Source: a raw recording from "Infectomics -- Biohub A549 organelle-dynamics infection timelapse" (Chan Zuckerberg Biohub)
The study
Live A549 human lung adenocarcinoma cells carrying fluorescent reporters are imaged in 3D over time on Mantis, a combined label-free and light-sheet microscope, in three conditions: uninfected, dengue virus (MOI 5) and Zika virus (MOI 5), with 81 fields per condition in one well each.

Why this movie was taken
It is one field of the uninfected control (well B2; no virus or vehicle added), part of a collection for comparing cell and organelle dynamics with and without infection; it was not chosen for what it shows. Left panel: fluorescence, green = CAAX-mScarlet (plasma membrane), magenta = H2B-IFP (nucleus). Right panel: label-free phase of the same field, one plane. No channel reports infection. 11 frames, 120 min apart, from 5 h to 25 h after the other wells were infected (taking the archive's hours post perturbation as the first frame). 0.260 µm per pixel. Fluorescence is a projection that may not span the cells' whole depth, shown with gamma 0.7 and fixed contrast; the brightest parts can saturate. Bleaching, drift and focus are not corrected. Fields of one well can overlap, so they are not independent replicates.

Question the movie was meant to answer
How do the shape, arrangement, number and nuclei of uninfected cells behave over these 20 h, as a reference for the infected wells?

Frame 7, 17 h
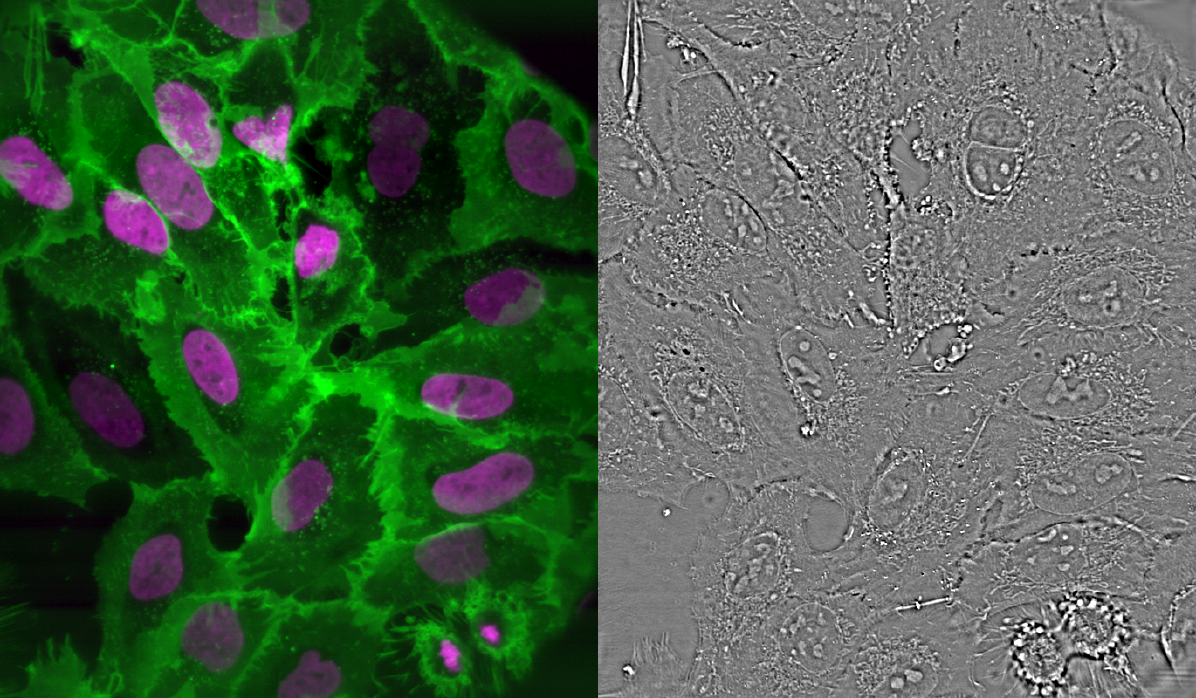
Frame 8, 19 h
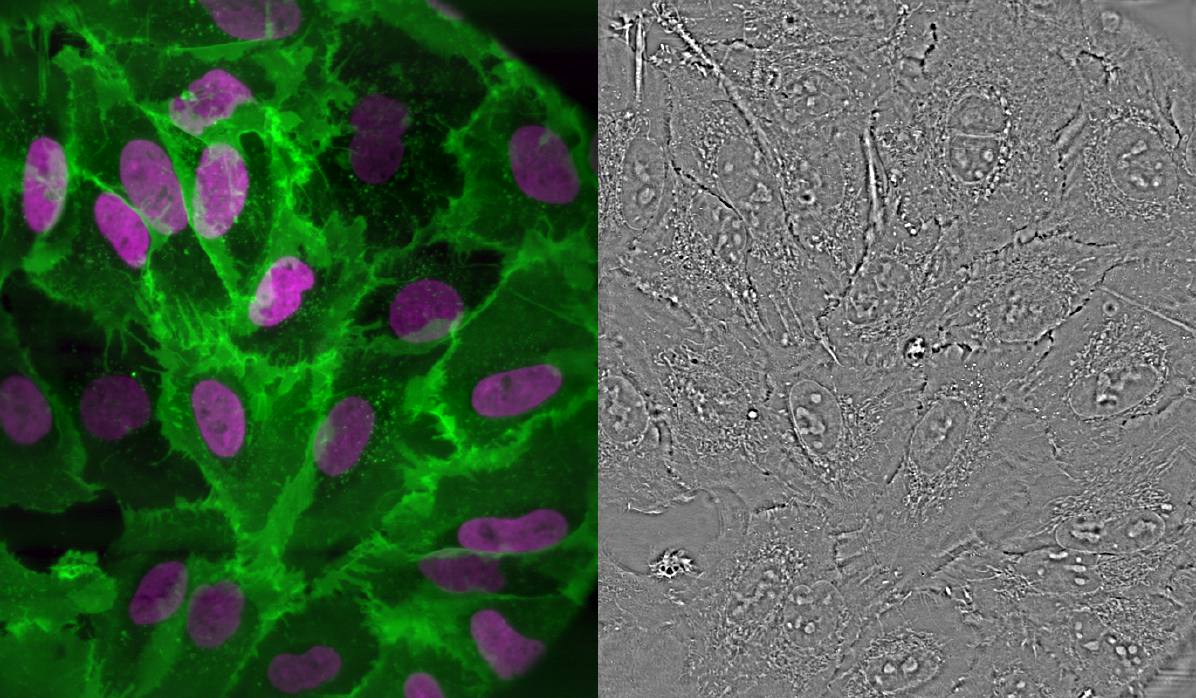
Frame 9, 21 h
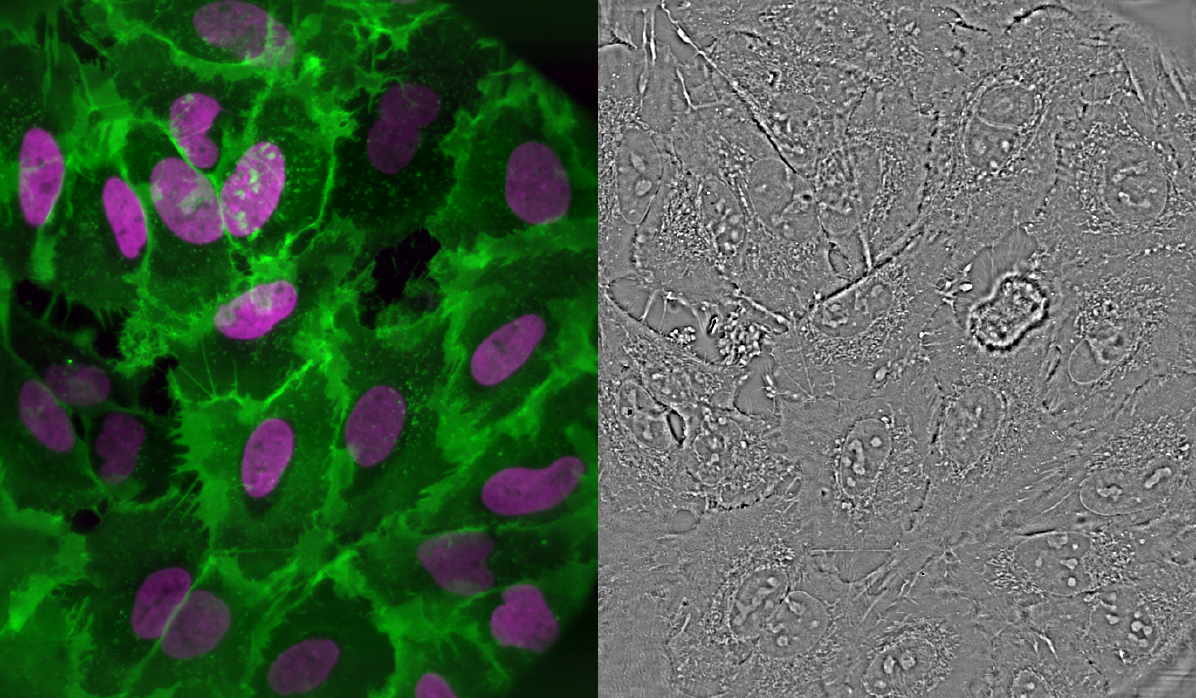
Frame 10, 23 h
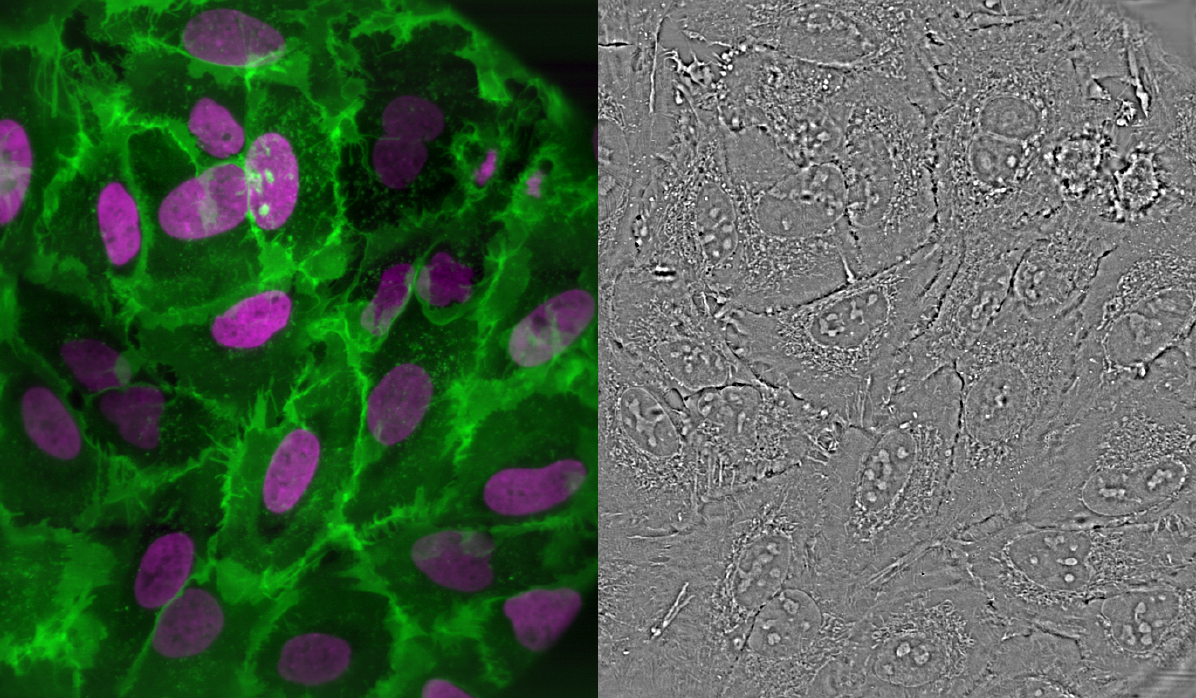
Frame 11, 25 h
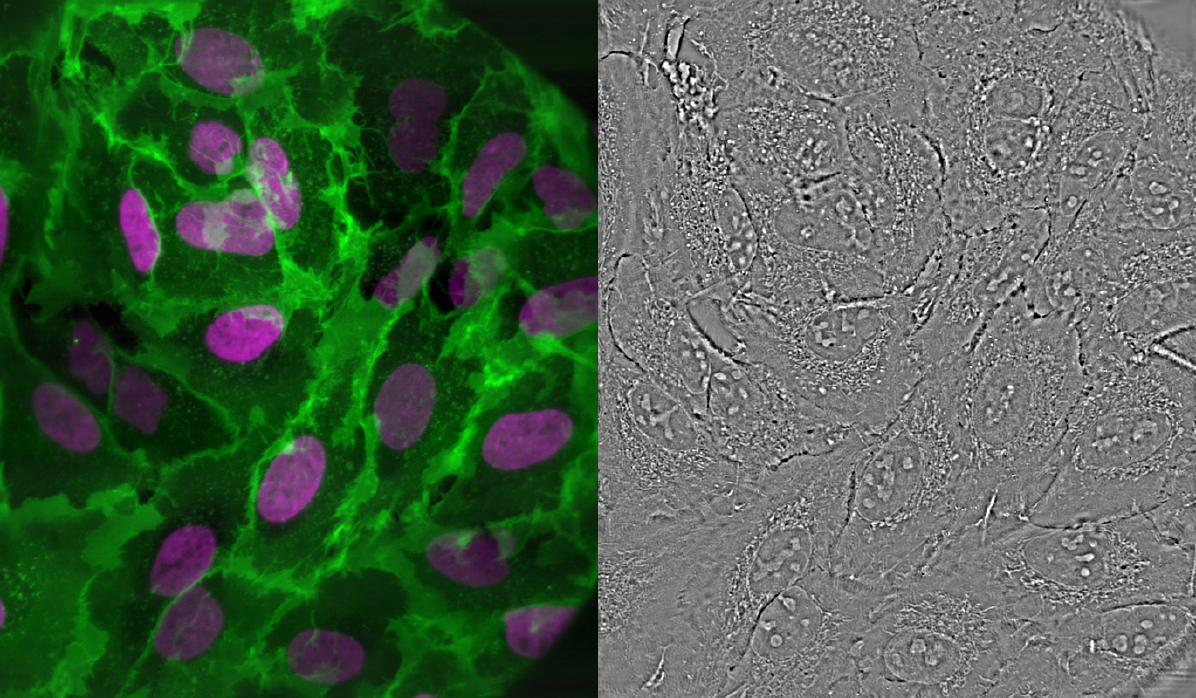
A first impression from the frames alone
Discrete CAAX blobs appear within one nucleus's outline, then coarsen into streaks. Seen: at 19 h this nucleus carries only faint CAAX streaks. At 21 h it shows many separate bright CAAX spots, largely confined to the nuclear outline. At 23 h they are fewer and larger, toward the side facing its neighbours, and at 25 h they are elongated folds. Neighbouring nuclei show broad, sharp-edged patches instead, so simple overlap by a neighbour explains this less well. Inference: the spots could be plasma-membrane folds or microvilli trapped over a squeezed nucleus, membrane-filled nuclear invaginations, or endosomes gathered above or below it. The notes only mention folds at 25 h.

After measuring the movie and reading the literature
Membrane clumps seen over one crowded cell nucleus
In one crowded uninfected lung-cancer cell, several bright flecks of the membrane marker overlapped the nucleus in a flattened image in at least two frames two hours apart; they are probably small surface folds or protrusions above or below it, but their depth could not be tested.

The test that would decide where this membrane lies, slices through the raw stack, could not be run. What follows concerns one nucleus in one movie.

At 21 h that nucleus, in a crowded group beside a three-way border, overlaps five separate bright patches of plasma-membrane marker, each about 3-15 um2. Four isolated patches remain at 23 h. In 861 nucleus-frames from six movies, only this nucleus at these two times has four or more. Weaker cases with three occur in the other uninfected fields. The survey missed the target at 25 h because it split the nucleus.

Several measurements narrow the first reading. Patches were already present at 19 h. Confinement is partial: five of seven large spots at 21 h lie inside the nucleus, which fills 36% of the cell's by-eye area (p 0.06), while two lie mainly or wholly outside; by area, spots are two to three times denser over the nucleus. Coarsening is not shown: total area changes little (551, 524, 491 px), and individual spots cannot be followed over 2 h.

Flattening the stack is itself enough to make surface membrane look nuclear. I therefore infer folds, ruffles or filopodium-borne flaps lying above or below the nucleus, from this cell or a neighbour. Irregular shape, accompanying thin lines, similar clumps outside the outline and later continuity with the border favour this. The concentration over the nucleus speaks against purely chance overlap, though a raised nucleus or a limited projection depth might produce it; that is untested.

The more interesting alternative is membrane pressing grooves into the nucleus. At 21 h chromatin signal under the patches is about 6% lower than under the same pattern rotated or mirrored (0 of 2000). Calibrated on 73 nucleus-frames, this test calls only two at p 0.05 or below, including this one. But there is no deficit at 19 h and none significant at 23 h, when patches are brightest; at 25 h it is weak (p 0.013), with part of the streak in a notch. Four frames were tried, and a second measure puts 21 h only at the 4.6th percentile. Endosomes or macropinosomes are less likely but lack a marker test.

The record has no paper and does not mention this. The nearest paper opened, PMC13650492, reports crowding-linked nuclear wrinkles; PMC4377574 reports surface structures indenting nuclei. What remains new is at most one example of clustered membrane spots over one nucleus. Cause, ownership, depth and any link to crowding are untested.

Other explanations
(a) Membrane pressed into grooves of the nucleus (about 15%). For: H2B under spots at 21 h is 0.959 against 1.020 +/- 0.020 for rotated or mirrored masks (0 of 2000). The null was calibrated on 73 nucleus-frames: 2 of 73 fall at p 0.05 or below, the target and one in the dengue movie, so it does not over-call. At 25 h H2B is 0.995 against 1.028 (p 0.013) and part of the streak lies in an H2B-poor notch (spot ratio 0.834). Against: no deficit at 19 h (1.059 against 1.041), none significant at 23 h when spots are brightest (0.992 against 1.007, p 0.24; p 0.225); four frames were tested; in a second measure the 21 h value is at the 4.6th percentile of 175. The nucleus was picked by its spots, and chromatin texture remains possible. (b) Endosomes or macropinosomes (about 10%). For: some 21 h spots look ring- or comma-shaped, and spots favour the nuclear area. Against: phase intensity at spots does not differ from the null (one plane, weak), and most spots are not round. No endosome marker. (c) Membranous debris (about 5%), untested. (d) Bleed-through, saturation or repeated frames: not supported.

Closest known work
Nearest opened: PMC13650492 (passages): nuclear envelope wrinkles increase with crowding in MCF10A cells, appear as neighbouring nuclei approach and reverse as they part. Same: crowding and nuclear folding in a human epithelial line. Differs: lamin B1 is the readout; a plasma-membrane marker was used for trypsin rounding; the passages read report no membrane clumps over nuclei. PMC4377574 (passages): invadopodia of melanoma cells indent the nucleus by 400-500 nm; those are about 0.5 um actin cores, not 3-15 um2 membrane spots. Abstracts only: PMC8355319 (ruffles and macropinosomes by lattice light-sheet), PMC5362417 (late endosomes in nuclear invaginations), PMC10173786 (lamellipodia-like protrusions at epithelial junctions). Left as new: at most one described example of clustered membrane spots projecting over one nucleus; the search was limited to ten queries at most of openly licensed papers.

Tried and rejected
Phase at spots: intensity never differs from the null; local phase variance is not raised at 19 or 21 h but is high at 23 h (98.8th percentile) and 25 h (94th); this could reflect the cell border nearby and supports no single model. That CAAX features in general dim H2B is rejected: median ratio 1.015 over 175 nucleus-frames, median z +0.29 over 73. Coarsening by linking spots: not possible. A check gave no output and a check failed on syntax; both were replaced by a check. Phase drift estimates of 0-1 px for frames 9-11 can be held at zero by the fixed pattern, so were not used.

